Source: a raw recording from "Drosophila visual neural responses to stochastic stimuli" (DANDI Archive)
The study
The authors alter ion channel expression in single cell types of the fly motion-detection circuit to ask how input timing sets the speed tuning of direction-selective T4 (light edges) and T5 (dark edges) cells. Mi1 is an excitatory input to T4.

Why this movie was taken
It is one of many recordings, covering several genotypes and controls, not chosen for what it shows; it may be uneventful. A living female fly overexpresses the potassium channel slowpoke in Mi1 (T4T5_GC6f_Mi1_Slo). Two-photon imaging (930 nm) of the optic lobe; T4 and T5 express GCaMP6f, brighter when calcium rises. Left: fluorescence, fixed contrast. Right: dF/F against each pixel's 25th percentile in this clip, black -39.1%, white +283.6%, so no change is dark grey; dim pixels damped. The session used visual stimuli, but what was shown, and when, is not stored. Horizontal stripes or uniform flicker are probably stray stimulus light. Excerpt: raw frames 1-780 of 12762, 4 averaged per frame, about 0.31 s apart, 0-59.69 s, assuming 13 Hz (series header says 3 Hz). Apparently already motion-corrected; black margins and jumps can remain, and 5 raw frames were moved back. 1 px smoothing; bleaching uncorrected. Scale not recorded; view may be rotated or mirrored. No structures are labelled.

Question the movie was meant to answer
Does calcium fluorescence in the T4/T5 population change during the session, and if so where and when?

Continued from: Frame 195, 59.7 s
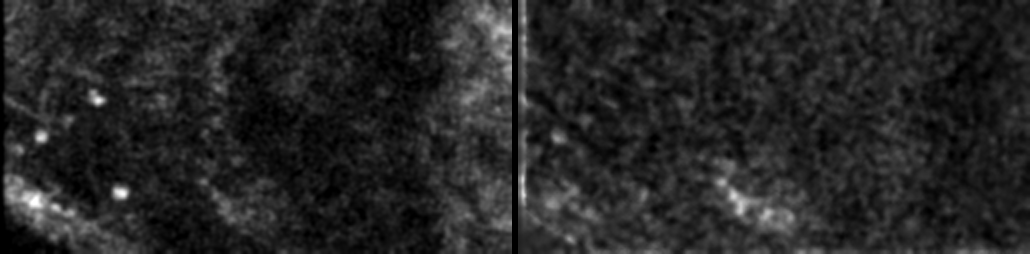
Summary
T4 and T5 neurons compute motion direction, and their retinotopic arbors should show calcium rising only where, and in the layer whose direction, the visual scene is moving. T4 compares differently timed inputs, including Mi1, whose signal extra slowpoke probably reshapes. The field is probably lobula plate, with an outer and a border band in the patchy zone, two fainter bands in the dim gap, and a cell-body zone beyond. A broad weak rise at 0.3-0.9 s faded over about 2 s, and neurites that came and went before about 10 s were mostly tissue motion. Calcium then swept along the arbors every 12 s: inward from the margin end at 10.8-13 s and 23.1-24.9 s, outward at 33.5-35.1 s and 45.5-47.1 s, and inward again from 59.1 s to the end. Activity entered or left the field edge at 11.1, 23.1, 35.1, 47.1 and 59.1 s. Inward sweeps ran mainly in the outer band; outward ones ran in the border band, and at 45.5-47.1 s in both gap bands too. Single arbors mostly fell back within about a second, and the population was quiet for several seconds between sweeps.

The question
Yes, locally. T4/T5 calcium fluorescence changes in five sweeps along neighbouring arbors, at the times above, in both dF/F and raw fluorescence while the compact spots move by only a pixel or two. The responses are very probably evoked: they recur every 12 s (at the assumed frame rate), and four of five other flies checked, including a control without the Mi1 manipulation, are most active at the same times; the fly with CT1 blocked follows only partly. The probable cell-body zone never rises by more than about 28%. Focal drift makes isolated single-frame events and fine fibres unreliable, notably the arcing neurite, which brightens independently of the sweeps. Without the stimulus record or cell-type labels, the clip cannot separate T4 from T5, and flies in different focal planes cannot show any effect of slowpoke.

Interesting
1. The direction of a sweep decides which band responds. Inward sweeps at 11 and 23 s gave about two and five times more signal in the outer than the border band; outward ones at 34 and 46 s gave several times more in the border band. In other work the first two lobula plate layers represent front-to-back and back-to-front motion (PMC5997761), so these may be those layers. Confidence is fairly high for the contrast and moderate for the layer names; known edge directions and layer markers would test it.

2. Gap bands join some sweeps, at 24 s inward and at 46 s outward, in the same order as the patchy zone. They may be the other two layers, driven by oblique motion or imperfect tuning, or neurites passing through. Confidence is low to moderate; edges moved along all four cardinal directions would help.

3. Each direction occurs at least twice in succession, perhaps once as a light edge and once as a dark edge. In some other flies a margin neuropil band brightens with the sweeps near 12 and 34 s but little near 24 and 46 s, as dendrites of one cell type would if polarity alternated. In this fly the margin is confounded by movement. Confidence is low; T4-only or T5-only labelling would settle it.

